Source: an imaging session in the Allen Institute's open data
# Layer 6 feedback neurons divide moving dots between patch cells and field cells

A small patch of moving dots and a whole screen of moving dots excited largely different sets of deep output cells in this mouse's visual cortex. One set responded to the patch and lost most of its response when the surroundings filled with dots. Another set, mixed in among the first, responded mainly when the surroundings were filled. Neither set, as a group, marked the moment when the patch moved against its background.

The same circuit held two further surprises. After a screenful of dots vanished, it often fell quiet and then rebounded a third of a second later, most strongly in a handful of unusually fast cells. And about a dozen neurons could apparently be watched at both ends at once, at the cell body and at a dendrite near the brain's surface.

## The cells and the experiment

The Ntsr1 mouse line labels corticothalamic neurons of layer 6. In primary visual cortex these cells send axons back to the thalamus, which supplies the cortex with its visual input. Other work shows that they excite thalamic relay cells directly and inhibit them through the reticular nucleus, so they can adjust what the cortex receives. Under anaesthesia they fire very rarely and are sharply tuned to the orientation and direction of stripes (Vélez-Fort et al., 2014).

Here they carried the calcium indicator jGCaMP8s in one awake, head-fixed, five-month-old female. Six planes, each 400 µm wide, were imaged 14 times a second for 69 minutes. Three planes, logged at 410, 455 and 495 µm, held 616 cell bodies. These depths are shallow for layer 6, so the cells' identity rests on the genetic label. Three more planes, at 33, 59 and 85 µm, held a mesh of fine processes.

The mouse had no task. It saw small flashed gratings that map receptive fields, full-screen drifting gratings, and two minutes each of grey and black screen. Then came 2,024 one-second bouts of bright dots moving on black, separated by half-second dark gaps. On a fifth of trials the dots formed a lone central patch, roughly 25° wide. On the rest they filled the screen, either uniformly or as a patch moving one way inside a surround moving another. Coherence, the share of dots moving together, was 0, 60 or 100%.

Responses below are percentage changes in fluorescence. Times run from the actual change on the screen, which came one second before the logged time. No running or eye measurements were available.

## Patch cells and field cells

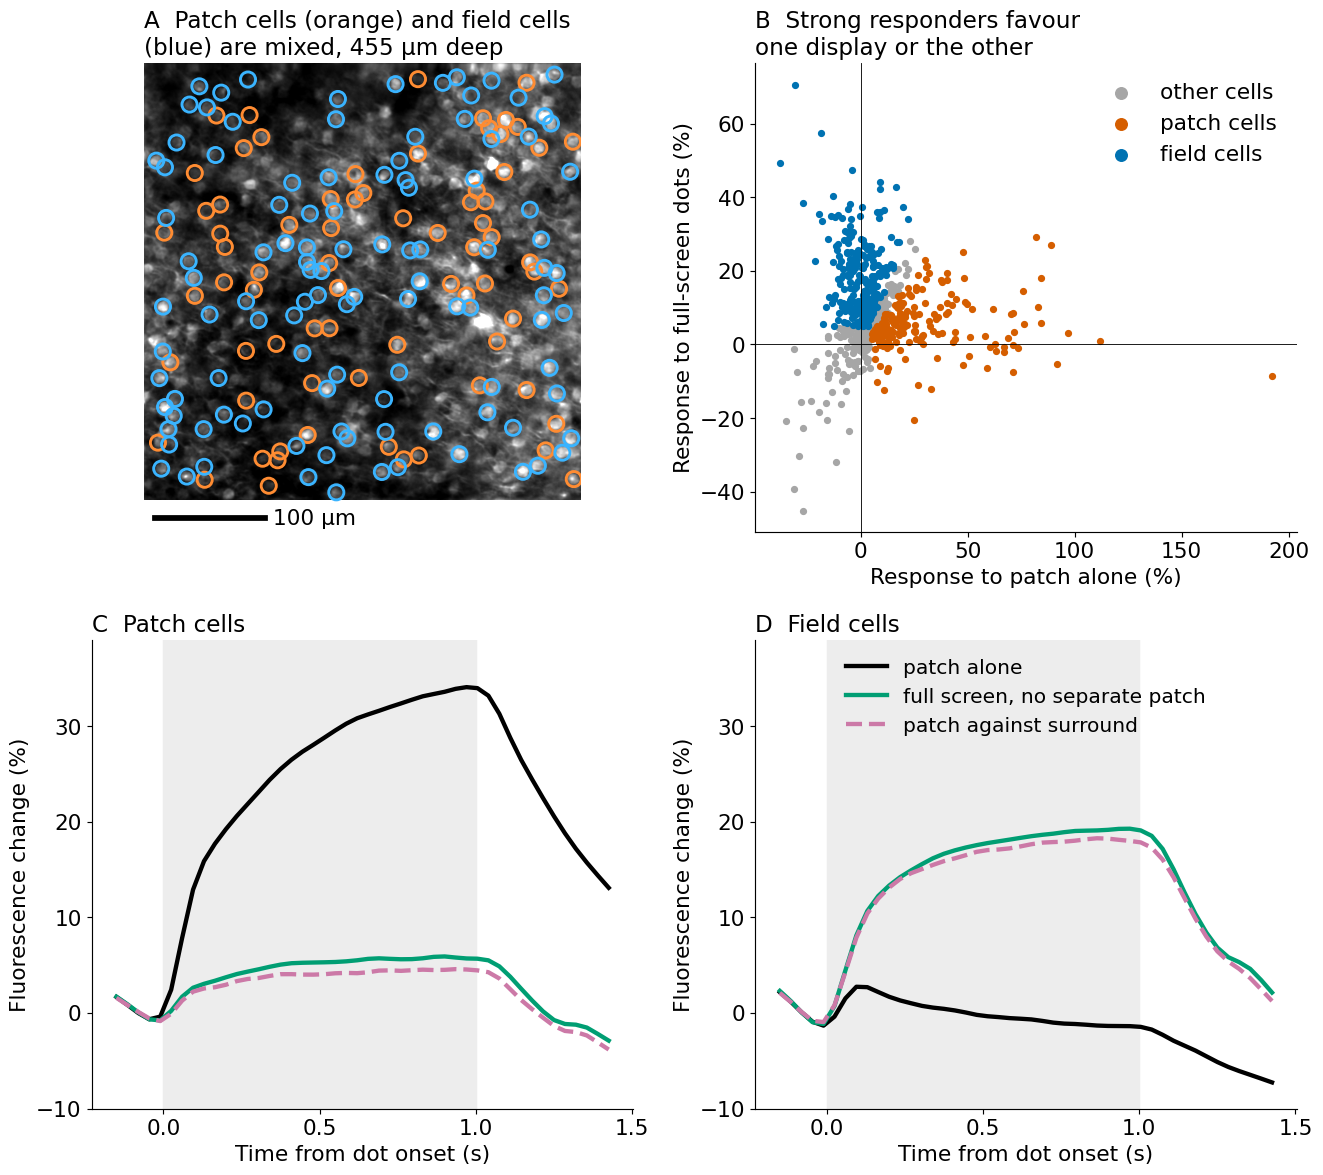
The average cell brightened by 8.5% for the patch and 9.5% for the full screen. Yet across cells, one response was a poor guide to the other. Their correlation was −0.05 when measured from the gap before each trial, and about 0.4 when measured from a long blank screen. Of the 616 cells, 176 (29%) clearly preferred the patch and 249 (40%) the full screen, where chance would give about 1% in all. I call them patch cells and field cells, though they are two arms of a continuous spread and need not be separate cell types.

The preference was stable. Patch cells picked in the first half of the dot trials gave, in the second half, 29% to the patch and 6% to the full screen. Field cells gave −1% and 18%. Calcium left over from the preceding trial lowers all these values; with a more generous baseline, each group still responded about four times more to its preferred display. The preference kept its sign in 98% of these cells whether or not the glow of surrounding tissue was subtracted.

The dull explanation is that field cells simply look at a part of the screen outside the patch. That is partly true. Among cells with receptive fields more than 15° from the screen centre, field cells outnumbered patch cells 54 to 25. The near-equal averages also depend on where the cells looked. These outlying cells gave 5% to the patch and 13% to the full screen, while cells within 10° of the centre gave 18% and 11%.

But within 10° of the centre there were still 44 field cells beside 49 patch cells. In 22 field cells, the patch's direction even mattered more than the surround's when both were shown, so they did see the patch. They gave only 2% to the patch alone, against 17% to the full screen.

Patch cells were not silenced by everything large. Full-screen gratings did not separate the groups: 69% of patch cells and 72% of field cells were tuned to them, with mean best responses of 49% and 52%. Adaptation to the commoner dot display may contribute, since patch cells gave 18% to the very first screenful and 7% to the second. That is weak evidence, because the first trial ended two minutes of darkness and field cells also fell by half.

The patch cells' responses to the two displays parted about 50 ms after onset, as soon as any response was visible. Such speed suggests that the suppression arrives with the thalamic input or comes from fast local inhibition. Because a screenful of dots also adds far more light than a patch does, some of it could begin in the retina. My guess is that field cells need excitation pooled over a wide area to reach threshold.

## A cell keeps its preferred direction from stripes to dots

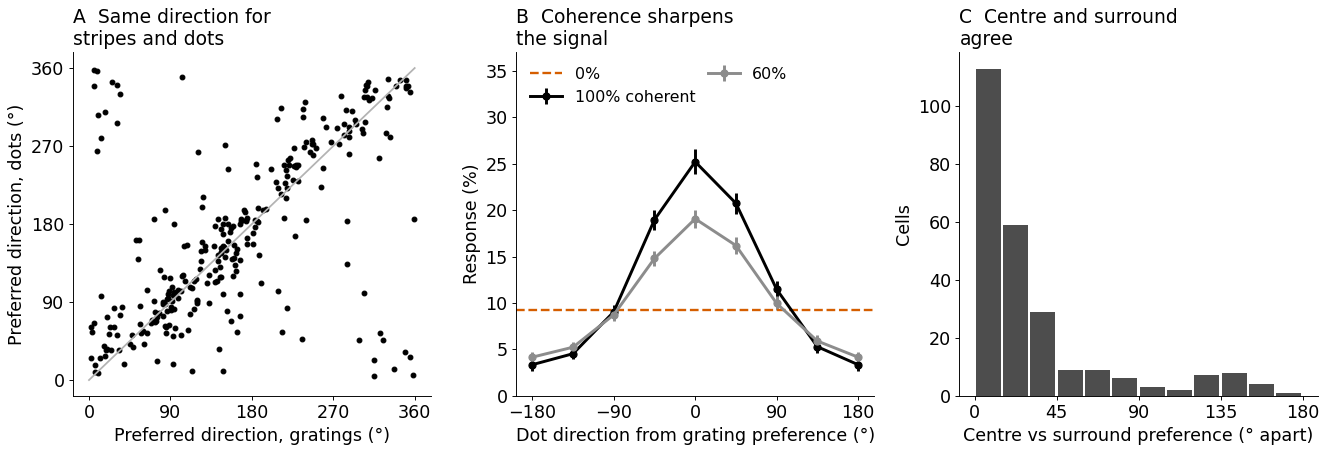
Gratings revealed tuning in 66% of cells and full-screen dots in 59%. Among the 286 cells tuned to both, the two preferred directions differed by a median of 21°, taking the logged grating and dot angles to turn in opposite senses, as the responses imply. They agreed within 45° in 76% of cells, against 26% for randomly paired cells.

The shape of the tuning changed greatly, however. With gratings, these cells gave 76% at their best direction, only 3–7% at 45° away, and 40% at the opposite direction, where the stripes have the same orientation. With dots they gave 33% at the best direction, 24% at 45° away and 3% at the opposite. A cell that looks like a sharp orientation detector under stripes thus becomes a broad, one-way motion detector under dots. This is what one expects of a narrow orientation filter with a directional bias, since a dot contains edges of every orientation.

Coherence pushed responses both ways. In grating-tuned cells, random motion gave 9%. Motion in the preferred direction raised this to 19% at partial coherence and 25% at full coherence, while opposite motion lowered it to 4% and 3%. Together the cells identified which of eight fully coherent directions had been shown on 99% of held-out trials. The thalamus could therefore receive a precise report of motion direction from this small piece of cortex.

## Opposing motion does not make the patch stand out

In the superficial superior colliculus, excitatory neurons are suppressed by a surround that moves with the centre and boosted by one that moves against it (Barchini et al., 2018). That makes a moving object stand out. These layer 6 cells mostly did something else.

An opposing surround gave a slightly smaller population response than uniform motion, 8.5% against 9.6%. It did not release the patch cells from suppression either: they gave 4.0% against 5.8%. Of 250 cells sensitive to the directions of both patch and surround, 80% preferred the same direction in both, within 45°. Only 13 preferred roughly opposite directions.

Adding the separate directional effects of patch and surround predicted each cell's tuning to uniform motion well (median correlation 0.94 among tuned cells). There were exceptions. A quarter of cells departed detectably from simple addition, and 34 responded more to opposed than to uniform motion, while 72 did the reverse.

Geometry probably explains much of the agreement. Receptive fields were about 23° wide and centred a median of 7° above the screen centre, so many straddled the patch's edge. Such a cell would sum its favourite motion on both sides of the border. A larger or better-centred patch might uncover opposition that this one missed.

## When the dots vanish, the circuit can dip and rebound

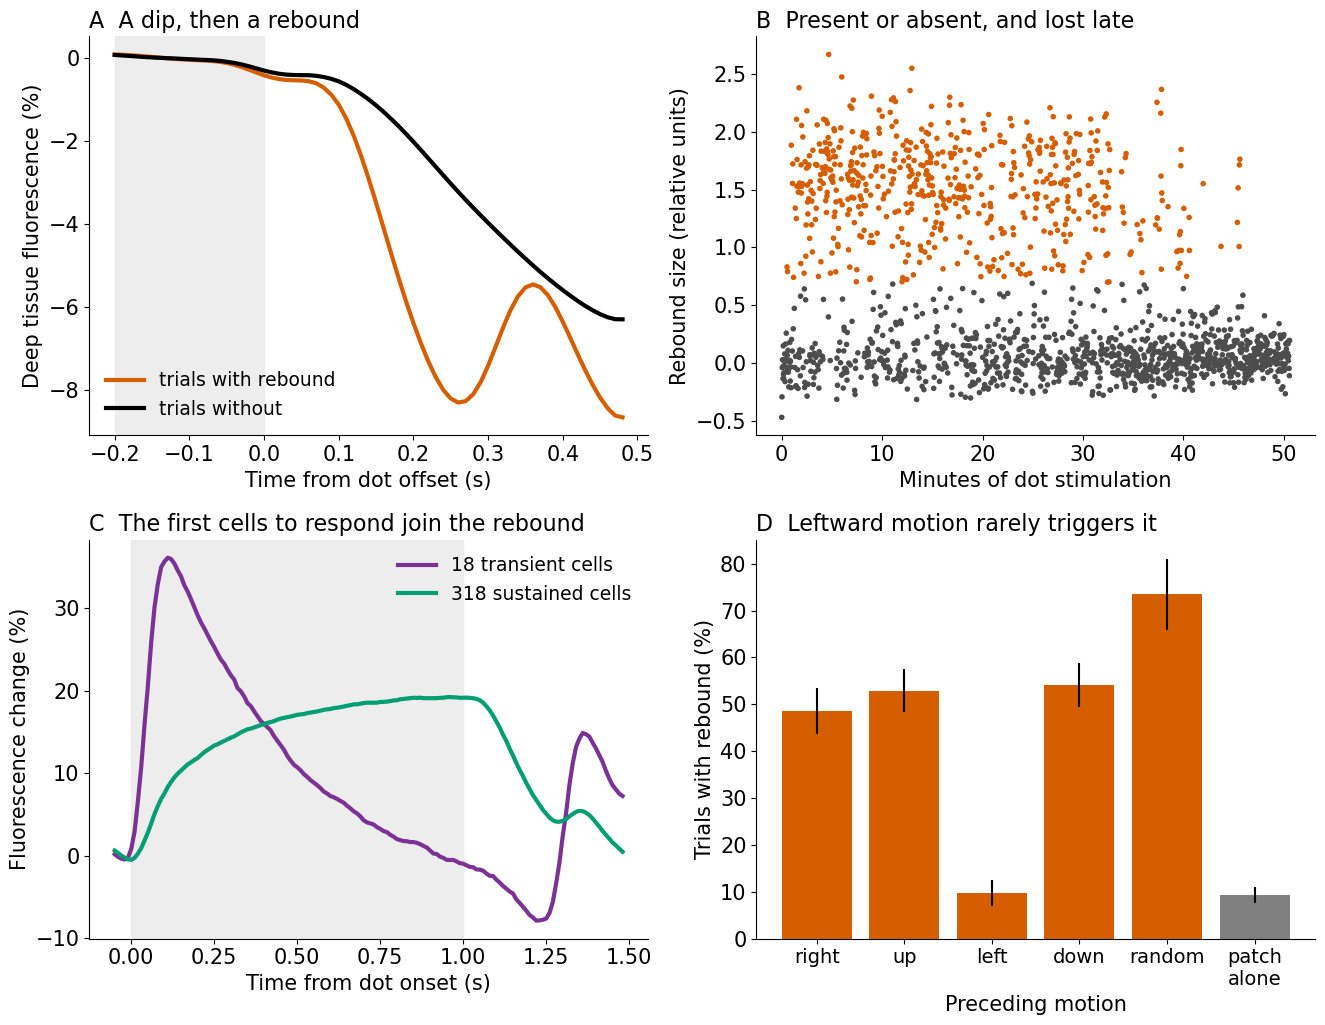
When a screenful of dots disappeared, the whole screen went dark and the deep tissue followed one of two courses. Usually its fluorescence decayed smoothly. On 577 of 1,628 trials it instead dropped steeply and then jumped up again, with nothing new on the screen. The jump was close to all-or-none and tightly timed. It came 0.32 s after offset, with half of all cases between 0.31 and 0.33 s.

The circuit's readiness to rebound changed over the session. Rebounds followed 8% of screen-filling trials in the first minute of dots, about 60% over the next 19 minutes, 39% over the following 15, and only 7% after that. Responses during the dots hardly changed over the same span; patch cells gave 30% early and 29% late. Rebounds also came in runs, with a 64% chance after a trial that had one and 35% after a trial that did not.

The preceding stimulus mattered too. In the first 35 minutes, rebounds followed 49% of screen-filling trials but 9% of lone patches, whose disappearance dims the screen far less. Most unexpectedly, fully coherent leftward motion of the surround or whole screen was followed by a rebound on only 10% of trials, against 52% for rightward, upward and downward motion and 74% for random motion.

Brain movement and stray screen light are unlikely causes. The jump was at least six times smaller in the superficial planes, and in the deep planes it singled out particular cells.

Other work describes 3–5 Hz oscillations that visual stimuli evoke in awake mouse cortex (Einstein et al., 2017). Such rhythms have been tied to the loop between thalamus and cortex (Nestvogel and McCormick, 2022) and to stimulus familiarity (Kissinger et al., 2018). The rebound is plausibly one cycle of this rhythm, cut short by the next trial. Thalamic cells that abruptly lose their drive could hyperpolarise and then fire a burst back to the cortex. The late disappearance may reflect a change in arousal. Leftward motion, probably toward the nose on this rig, might prevent the rebound by provoking eye movements. All three ideas are guesses.

## The fastest cells are the strongest rebounders

Among cells clearly excited by screen-filling dots late in the session, 318 kept responding throughout the second. Their calcium reached half its peak in a median of 186 ms. Another 18 cells, 3% of the whole population, gave a brief response that reached half its peak in about 44 ms and then faded. Part of this gap arises because calcium accumulates during sustained firing, so it overstates the difference in first spikes.

The transient cells cared less about what moved. Only 28% were tuned to gratings, against 77% of the sustained cells.

They were also the cells most engaged by the rebound. Although they were identified late, when rebounds had nearly stopped, 13 of the 18 reliably joined the earlier rebounds, against 28 of the 318 sustained cells. On those trials the typical transient cell jumped by 18%, far more than the tissue around it.

A small subgroup that responds early, with little tuning, and again during a suspected thalamic burst looks like a set of cells with strong direct thalamic input. That wiring is a hypothesis. If it is right, the thalamus gets two kinds of reply from layer 6: a quick notice that something has happened, and a lasting description of what it is.

## Cell bodies share their large events with dendrites near the surface

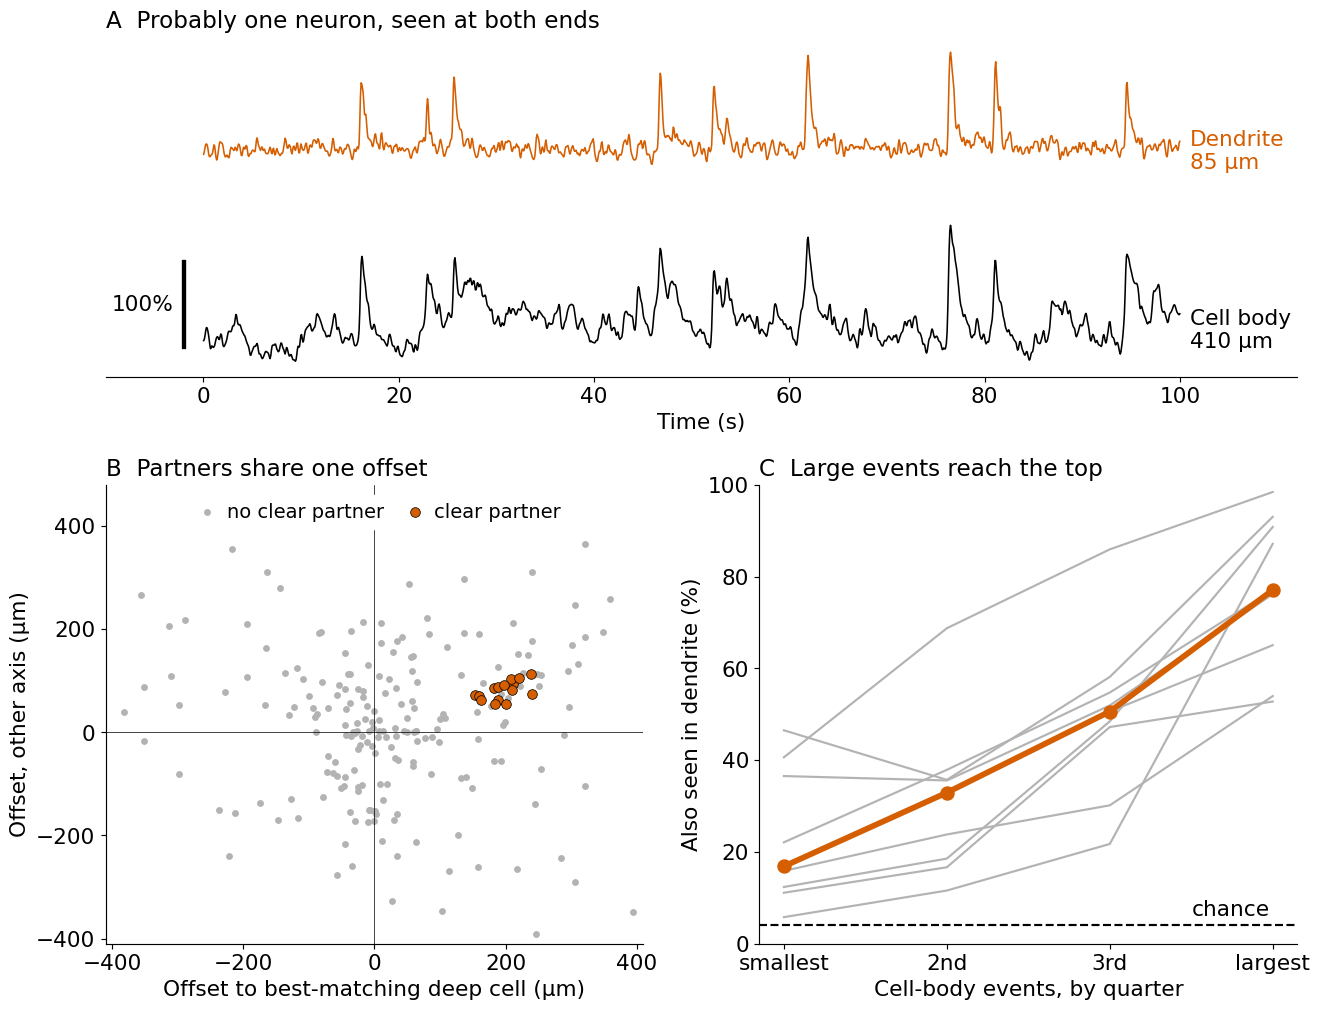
Fifteen of 222 superficial segments shared their moment-to-moment fluctuations with one particular deep partner, at least twice as strongly as with any other. They had 13 partners between them. Position played no part in the matching, yet every partner lay 169–264 µm to the same side, in a narrow wedge that held only 2% of the candidates.

Optical leakage between planes would put partners directly beneath one another. A shared sideways offset instead fits parallel apical dendrites running at about 30° to the microscope's axis. The superficial receptive fields were shifted about 11° downward from the deep ones, roughly as that slant predicts. So some of these neurons very probably reach layer 1 or its border, although no dendrite was traced.

In the nine clearest pairs, large events nearly always appeared at both ends. A median of 89% of large dendritic events coincided with a rise in the cell body, and 88% of large cell-body events with a rise in the dendrite, against about 9% by chance.

Smaller events were shared less often. With these included and a stricter test for a match, 43% of cell-body events appeared in the dendrite, against 4% by chance, and about half of dendritic events appeared in the cell body. The share of cell-body events seen in the dendrite rose from 17% for the smallest quarter to 77% for the largest. A faint dendrite would hide small events in any case. But its signal also grew out of proportion: relative to the cell body's, it was nearly twice as large for the largest quarter as for the smallest.

In layer 5 neurons, bursts of spikes are thought to invade the distant dendrite while slow firing fails to (Francioni et al., 2019). The same mechanism would fit here, although the imaging was too slow to show at which end an event began.

The superficial processes showed little direction tuning of any kind. Only 7% were tuned to gratings and 9% to dots, against 66% and 59% of cell bodies. Their signals were weaker, but for gratings a wide gap remained at matched signal quality. If mainly bursts reach them, much of a cell's tuned firing may never show near the surface.

## Few visible cells are silent, and neighbours are unalike

The reputation of these neurons for near silence did not hold among the visible cells. Some 93% distinguished among the dot displays and 77% responded according to the position of a flashed grating. Only 11 cells (2%) showed no selectivity for any stimulus, and they had weak signals. Another response pattern ran backwards: 44 cells dimmed during screen-filling dots and brightened afterwards, though only half of them dimmed before background subtraction. Wakefulness, a sensitive indicator and a varied stimulus set probably all raise the count of responsive cells. Cells that never fire may also be too dim to find.

Cortical position governed where a cell looked. Receptive fields moved about 7.5° horizontally and 3.5° vertically per 100 µm along the two axes of the map. Position said little about what a cell preferred. Patch and field cells 25–50 µm apart belonged to the same group 49% of the time, against 52% by chance, and their neighbours' preferred directions were essentially unrelated to their own. Only cells closer than 25 µm were slightly more alike, which shared light could explain. The balance of the two groups did not differ reliably across the three depths.

Trial-to-trial fluctuations were only weakly shared. Their correlation fell from 0.06 between the closest neighbours to 0.04 beyond 200 µm. Allowing for calcium left by the preceding trial, it was 0.05 within the patch or field group and 0.04 between the groups. On blank screens even that difference vanished. The groups may draw on partly different visual inputs, but at rest they did not behave as separate networks.

## What this suggests about the feedback

In this one mouse, the identity of the active feedback neurons said a great deal about both the extent and the direction of motion. Filling the screen with dots largely exchanged one set of active cells for another, even among cells that looked at the patch. A thalamic cell that pooled both sets would lose much of that distinction, whereas one wired selectively to patch cells or field cells could be adjusted differently for a lone object and a moving scene. Whether the two groups have different targets in the thalamus is the main question this session leaves open.

